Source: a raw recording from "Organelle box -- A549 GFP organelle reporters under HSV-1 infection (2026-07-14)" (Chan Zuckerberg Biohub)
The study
Live A549 human lung adenocarcinoma cells, each well carrying one GFP-tagged organelle marker (six markers in all), are left uninfected or infected with mCherry-tagged herpes simplex virus 1 (HSV-1) at MOI 3 and imaged every 3 h on a spinning-disk confocal.

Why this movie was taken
It is one of many fields collected to follow organelles during infection; nobody chose it for what it shows. For this marker there are 32 infected fields (wells C1, D1) and 16 uninfected fields (A1, B1). This field is infected. Top left: GFP-NCLN, an endoplasmic reticulum marker (maximum projection, which may not span the cells' whole depth). Top right: label-free phase, one plane. Bottom left: viral mCherry, which fills infected cells, one plane. Bottom right: Hoechst (DNA), one plane. Seven frames, at 0, 3, 6, 9, 12, 15 and 18 h after virus addition; 0.351 µm per pixel. Fluorescence is shown at fixed contrast with gamma 0.7, and the brightest parts can saturate. Bleaching, drift and focus are uncorrected. Cells can move, divide or detach unseen between frames.

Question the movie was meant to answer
Do the endoplasmic reticulum marker, cell shape, nuclear DNA and viral mCherry signal change over 18 h after virus addition, and if so when and in which cells?

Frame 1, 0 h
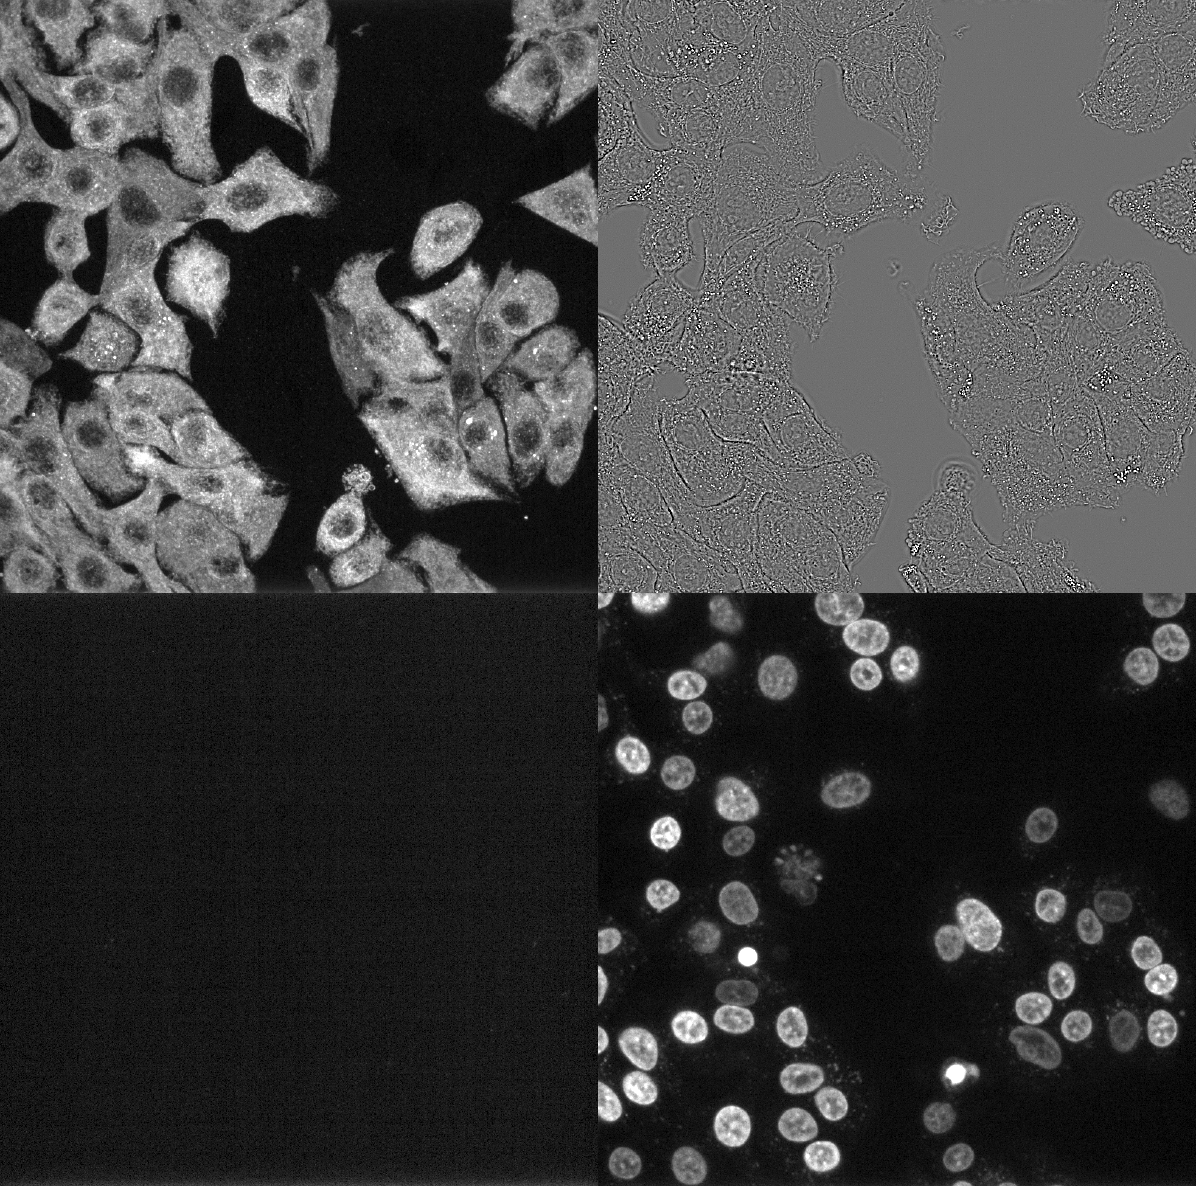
These A549 lung epithelial cells form flat, adherent islands separated by bare substrate. GFP-NCLN tags nicalin, an ER membrane protein that, from other work, belongs to a translocon complex helping insert multi-spanning membrane proteins (PMC7505659). The ER runs through the whole cytoplasm and is continuous with the nuclear envelope, so the marker fills each cell out to its edges and leaves the nucleus as a dark oval. Marker level varies between cells, probably reflecting differences in expression and thickness.

HSV-1 is known to deliver its genome through nuclear pores, replicate in the nucleus, push host chromatin aside, and load the ER and nuclear membranes with viral glycoproteins. The experiment asks whether ER, DNA and cell shape follow that course.

At 0 h no cell shows viral mCherry above background, as expected before viral genes have had time to be expressed. Most nuclei are smooth ovals with textured chromatin. One spiky-edged cell facing the gap has no clear nuclear shadow in its ER and scattered DNA clumps. The clumps are no brighter than ordinary interphase nuclei, whereas mitotic chromosomes in uninfected fields are far brighter, so a fragmented or multilobed nucleus is likelier than mitosis. Two very compact, bright DNA bodies, one matching a blebbed cell remnant, look apoptotic, so some death precedes any effect of infection.

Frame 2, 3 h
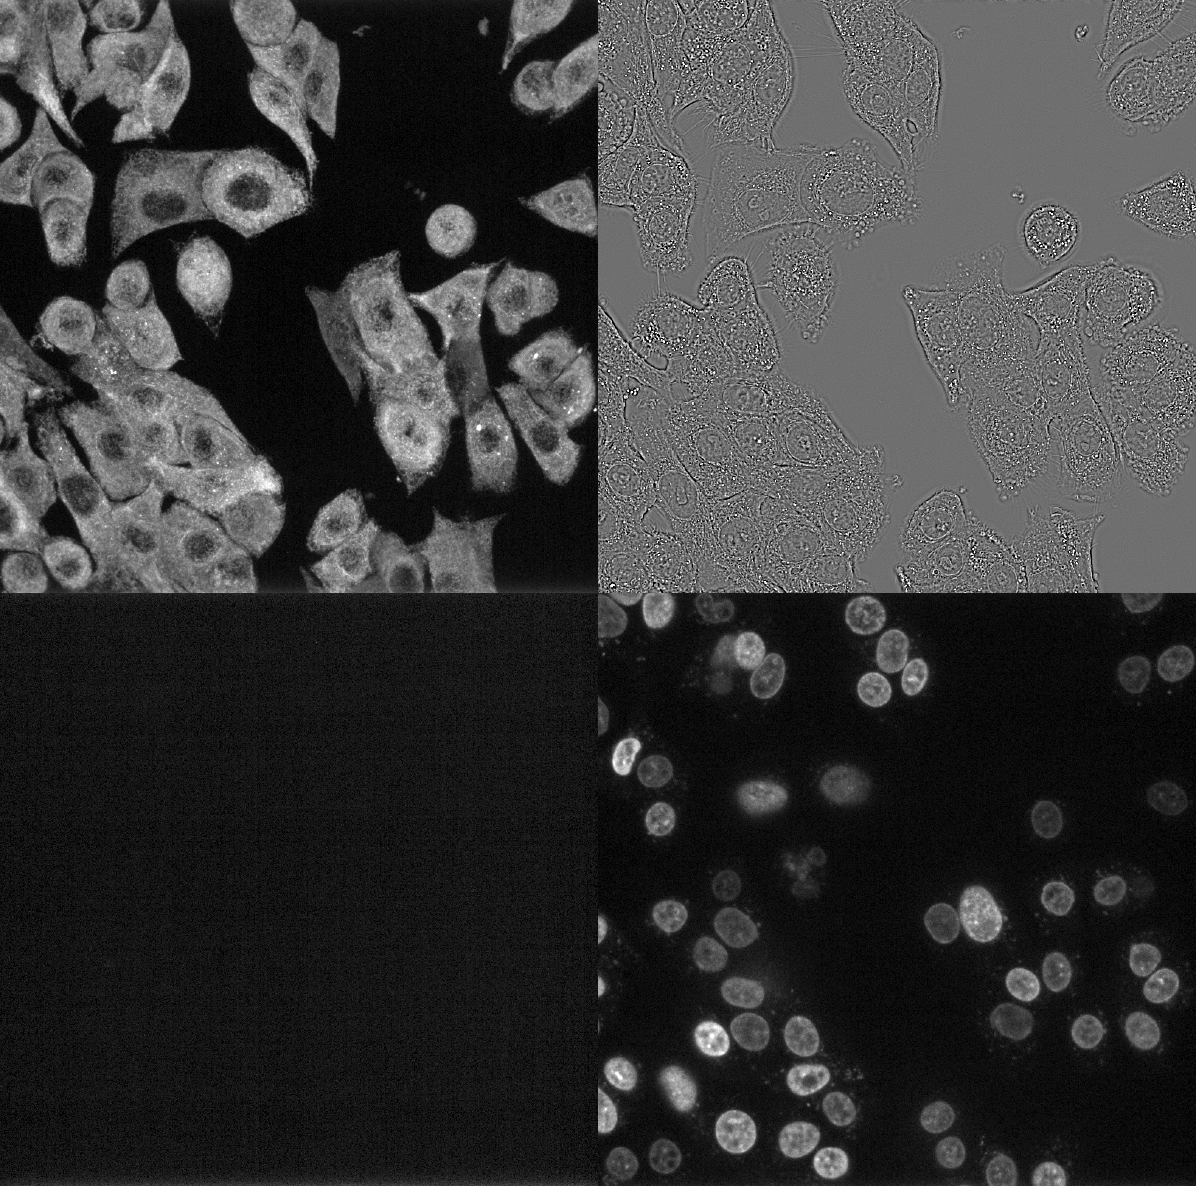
Many cells are pulling in their edges before any viral mCherry is detectable. The isolated cell in the gap has gone from oval to nearly circular. Its nucleus remains oval with uncondensed DNA, which argues against mitotic rounding. Other cells have become more compact, and gaps have opened within the islands, so ER-filled cytoplasm falls from about 63% to 55% of the field. GFP-NCLN still fills the cytoplasm around dark nuclei, so the ER appears to be following cell shape rather than breaking up; its brighter ring around some nuclei probably reflects thicker cytoplasm.

Two uninfected fields spread slightly over the same interval, while two other infected fields contract like this one, so the retraction goes with virus exposure rather than ordinary motility. HSV-1 immediate-early genes are usually active by 3 h and could be loosening adhesion, although nothing here reports them, and virus entry or the inoculum could contribute. Many nuclei look dimmer, but Hoechst also falls in uninfected fields, so bleaching or focus may account for part of it.

The spiky cell has not divided and still holds several DNA lobes, as expected of a fragmented or multilobed nucleus. Both apoptotic bodies are gone, probably detached.

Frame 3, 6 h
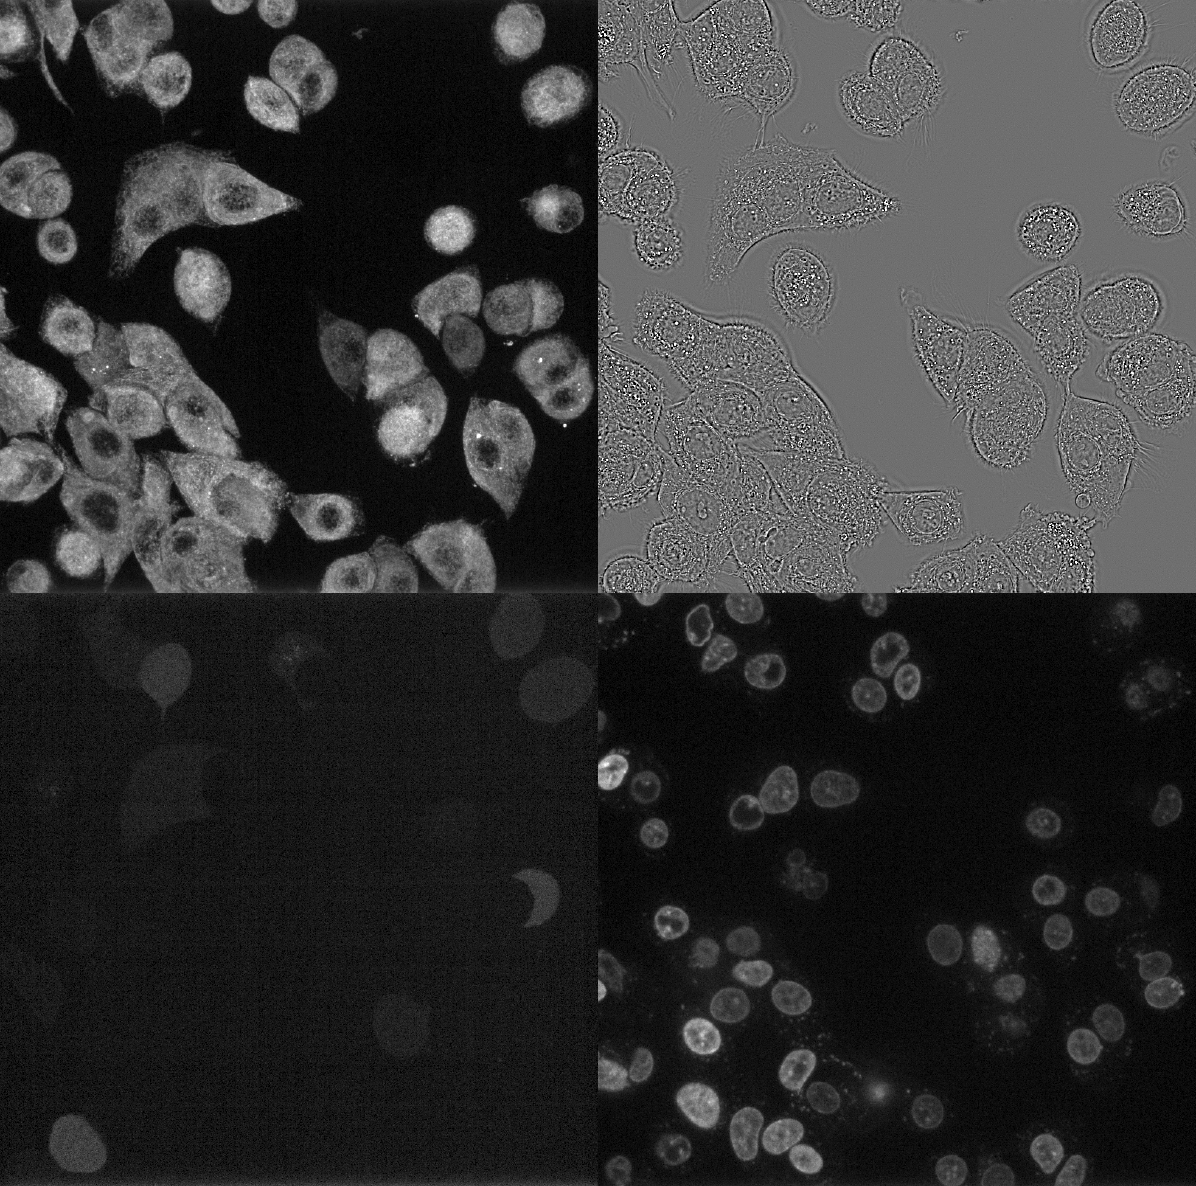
Viral gene expression has now become detectable, and unevenly so. Weak mCherry reaches roughly a third of the cells or fewer, probably because cells differ in how many genomes entered and how soon expression began; onset more than 3 h apart is known for HSV-1 cultures at similar MOI (PMC5671993). Two of the faint cells already hold mCherry puncta. In several positive cells, Hoechst-dark holes have opened inside the nucleus and DNA lines the rim. This fits viral replication compartments displacing host chromatin, which in Vero cells begins at about 4 h (PMC6832731), although nucleoli also exclude Hoechst and no viral DNA is labelled. A few hollowed nuclei lack clear mCherry, so nuclear change may precede a visible reporter.

Retraction has spread: islands have split into compact or rounded cells joined by narrow contacts, and cytoplasm now covers about 43% of the field, while uninfected cells keep spreading. Some rounded cells are mCherry-positive, but many retracted cells are not, and one positive cell remains spread, so reporter level does not predict shape. GFP-NCLN stays throughout the cytoplasm; its stronger signal over rounded cells probably reflects ER stacked through greater thickness. The spiky cell still holds separate DNA lobes and has not divided.

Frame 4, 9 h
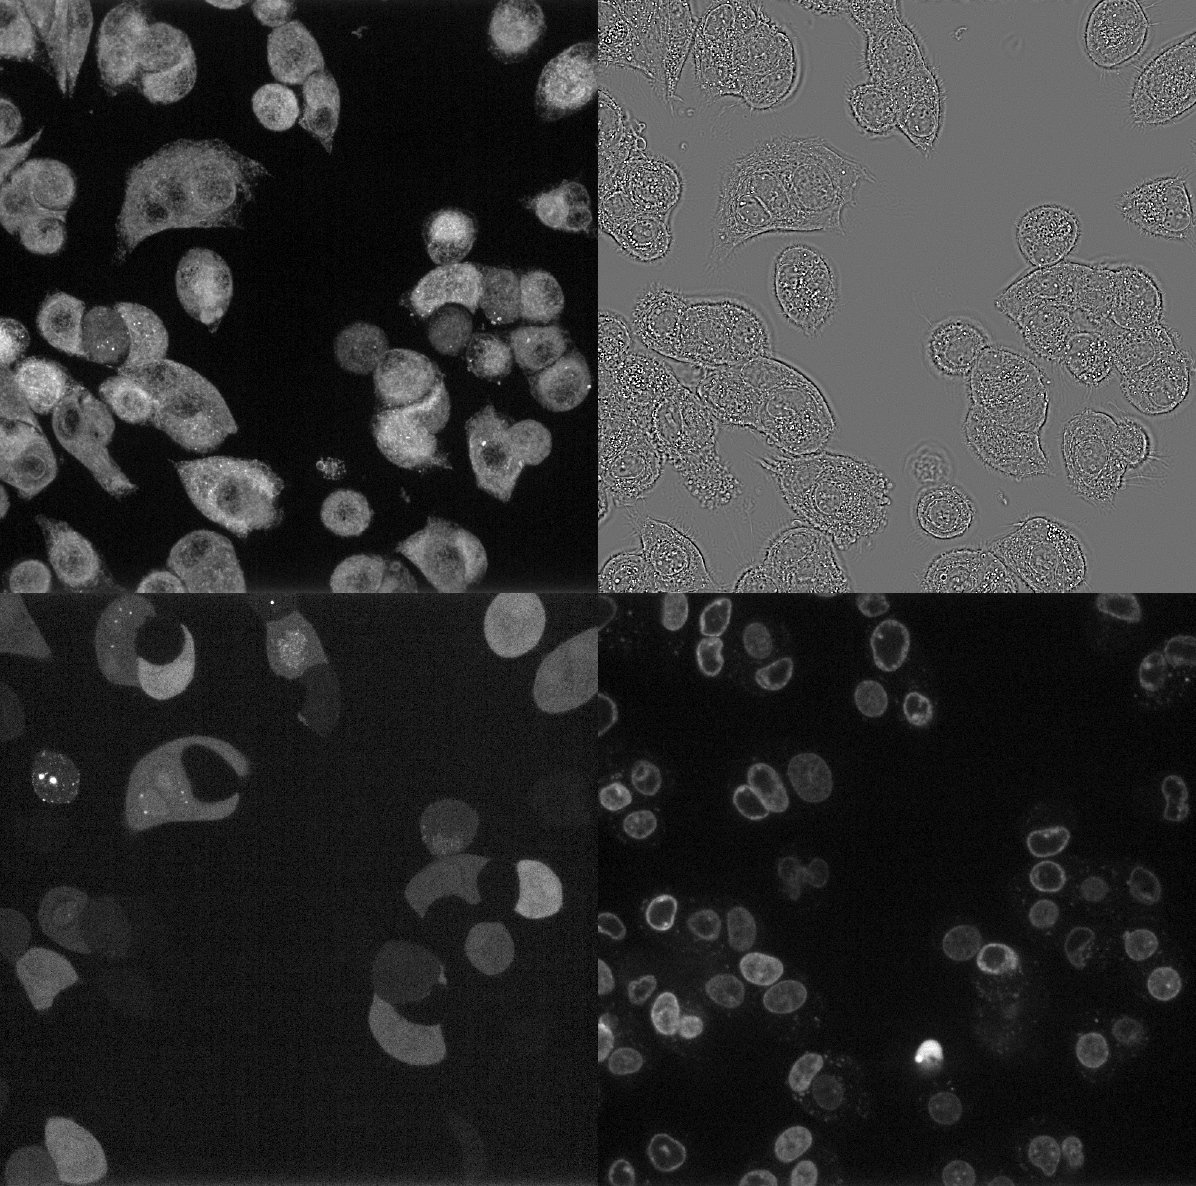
Viral gene expression has strengthened and spread, so mCherry now fills roughly half the cells and is much brighter in several already positive at 6 h. Nuclear remodelling largely tracks it: most positive cells have DNA pressed to the rim around a dark interior, as expected if replication compartments are enlarging, whereas few negative cells do. The large spread positive cell has two hollowed nuclei, while the negative neighbour it wraps around keeps evenly stained DNA. That sharp boundary argues against fusion there. mCherry puncta are now bright in a few positive cells, perhaps aggregates or virus-protein assemblies.

The lower island has split further. A spindle-shaped negative cell has become a disc, so shape change still isn't tied to detectable reporter. Nearby, two apposed negative cells, one with brighter ER cupping a dimmer one, show small blebs along their free margin. GFP-NCLN persists, but one rounded positive cell now concentrates ER beside its hollowed nucleus, probably by nuclear crowding or repositioning.

A fragment with condensed DNA looks apoptotic; its origin is unclear. The lobed-nucleus cell remains mCherry-negative.

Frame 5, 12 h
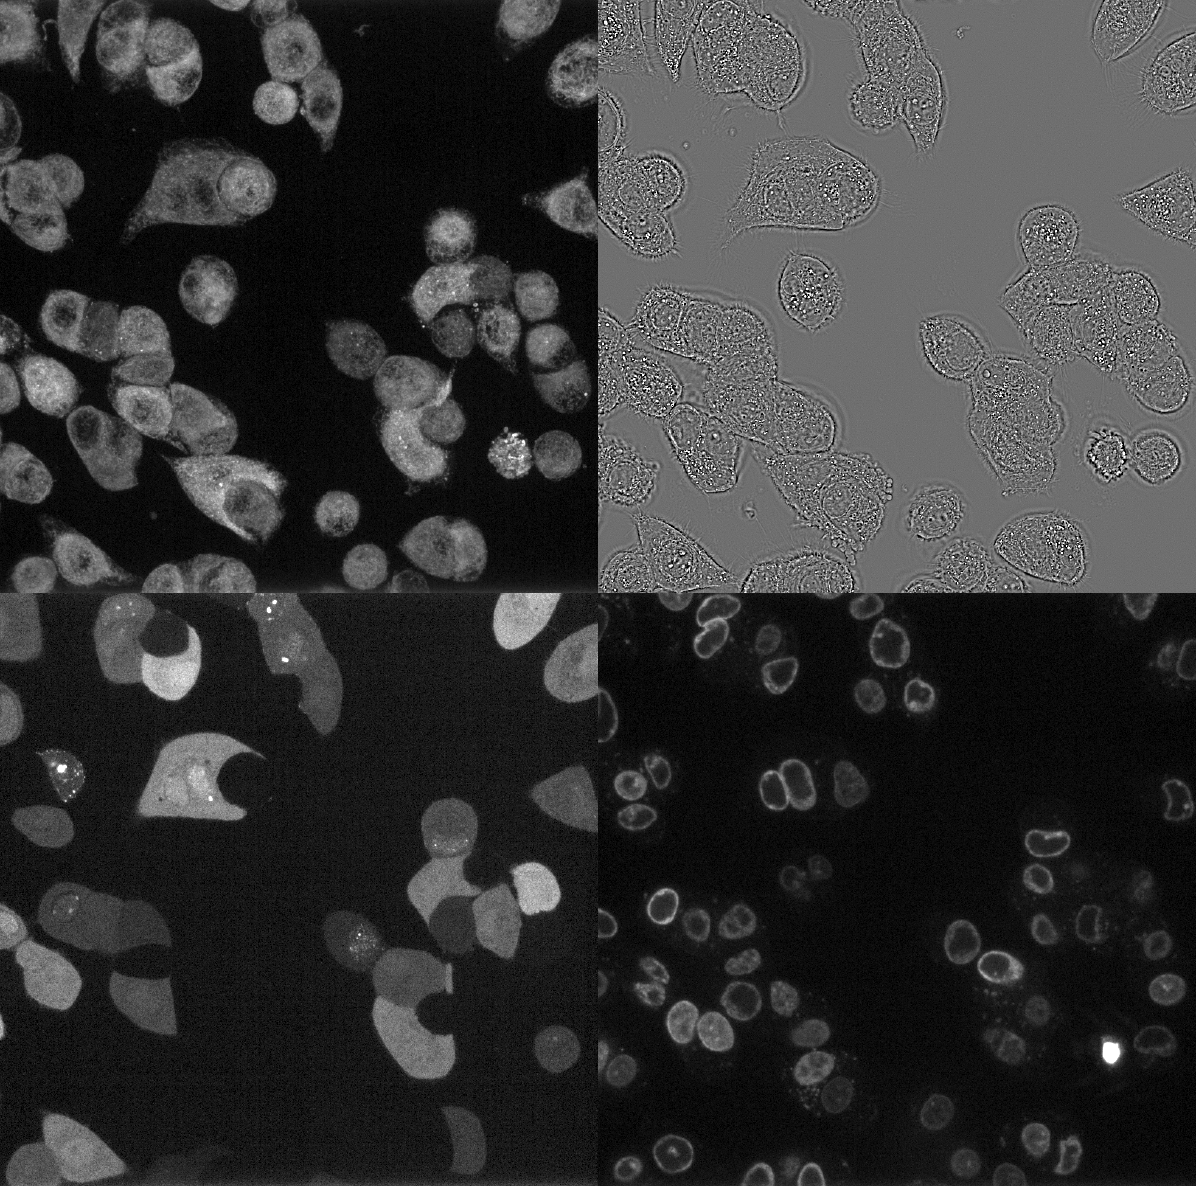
Viral expression is still recruiting cells: mCherry now fills most of them and has brightened in many that were already positive. The triangular cell at the field's edge had a hollowed nucleus before clear reporter and is now positive, which supports chromatin displacement preceding detectable mCherry. The disc-shaped cell beside the central cluster gained mCherry puncta as its DNA moved to the rim. In the large spread cell, mCherry is now brighter over its two hollowed nuclei, perhaps because the tagged product accumulates at replication or assembly sites. Its still-negative neighbour has rounded but keeps evenly stained DNA.

Rounding isn't one-way: that disc and a strongly positive round cell have elongated again. GFP-NCLN still fills most cells, but in one strongly positive cell at the field's edge it has become a coarse meshwork with dark gaps, some of them nuclear shadows, which may mark local ER displacement. One mCherry-negative cell has shrunk, with clumped ER and condensed DNA, probably apoptosis of one of a previously intact pair.

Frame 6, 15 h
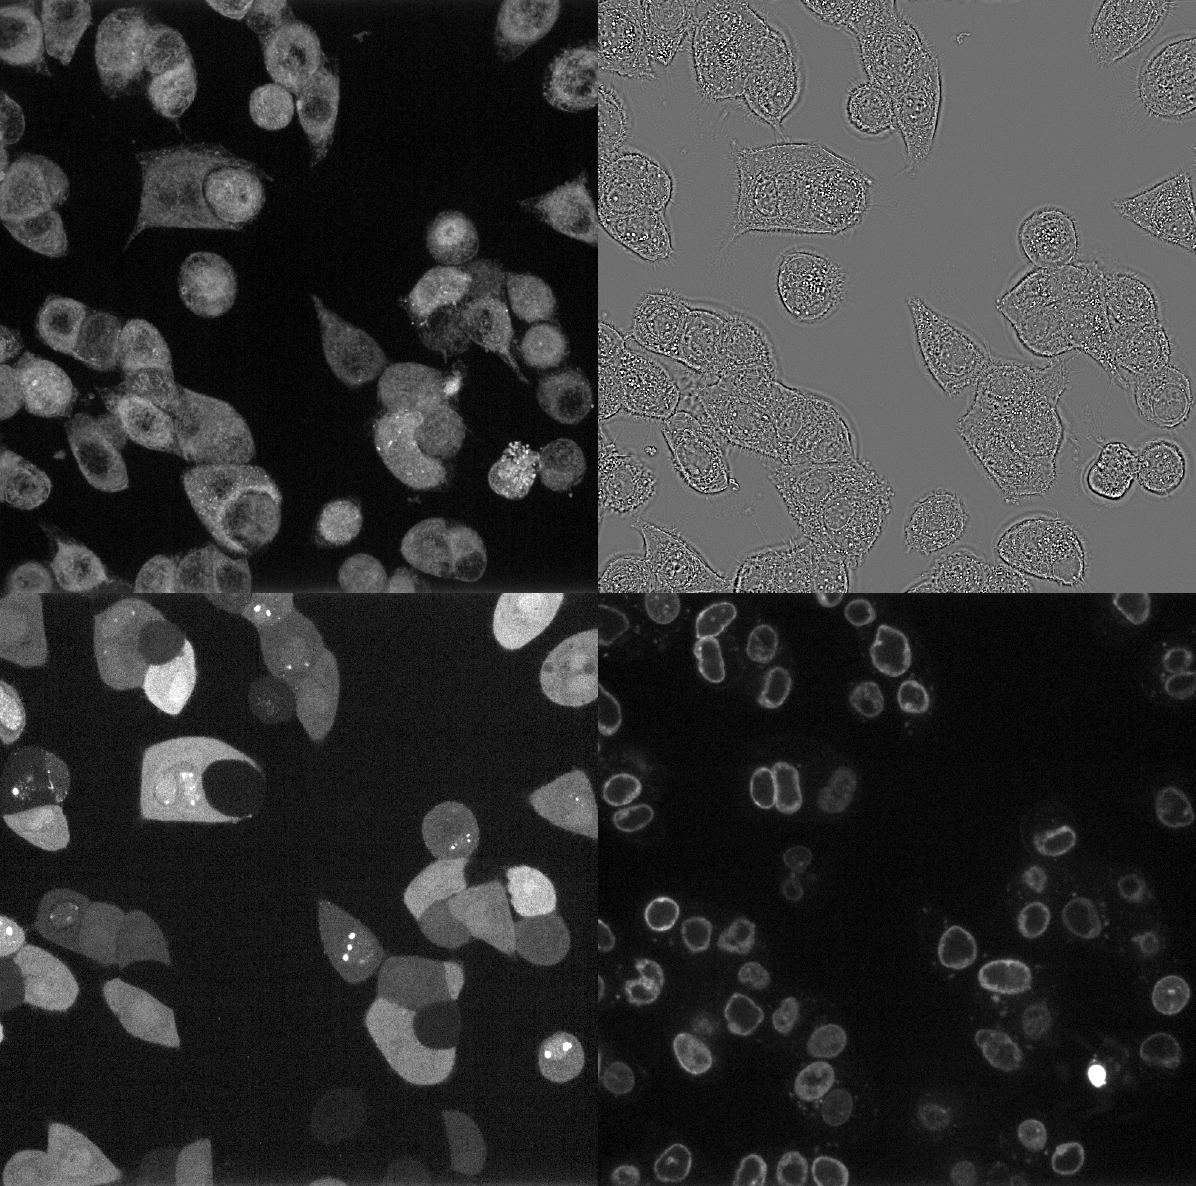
Viral expression is now reaching late starters while nuclear assemblies mature in cells already infected. About three-quarters of cells are positive. Weak mCherry appears in several previously negative or barely positive cells, including a small round cell that also has puncta; slow onset or secondary spread could explain this. The large cell's wrapped neighbour is among them: its signal is faint, about 1.6 times background, but even out to its free edge, so it is not just glare from the bright cell around it. Its DNA has become uneven and indented without clear hollowing.

In the former disc, many fine puncta have given way to a few large ones over its hollowed nucleus, and similar spots now lie over nuclei in the large spread cell and the round cell beside the apoptotic one. This suggests tagged product coalescing at replication or assembly sites, but another cell's puncta lie largely outside its nucleus, so they are probably not all one structure. The cradled pair stays negative without clear nuclear hollowing.

The former disc has stretched into a teardrop, so infected cells can still respread. GFP-NCLN remains distributed around most nuclei; it is grossly clumped only in the apoptotic cell, but patchy with dark gaps in a couple of cells at the field's edge.

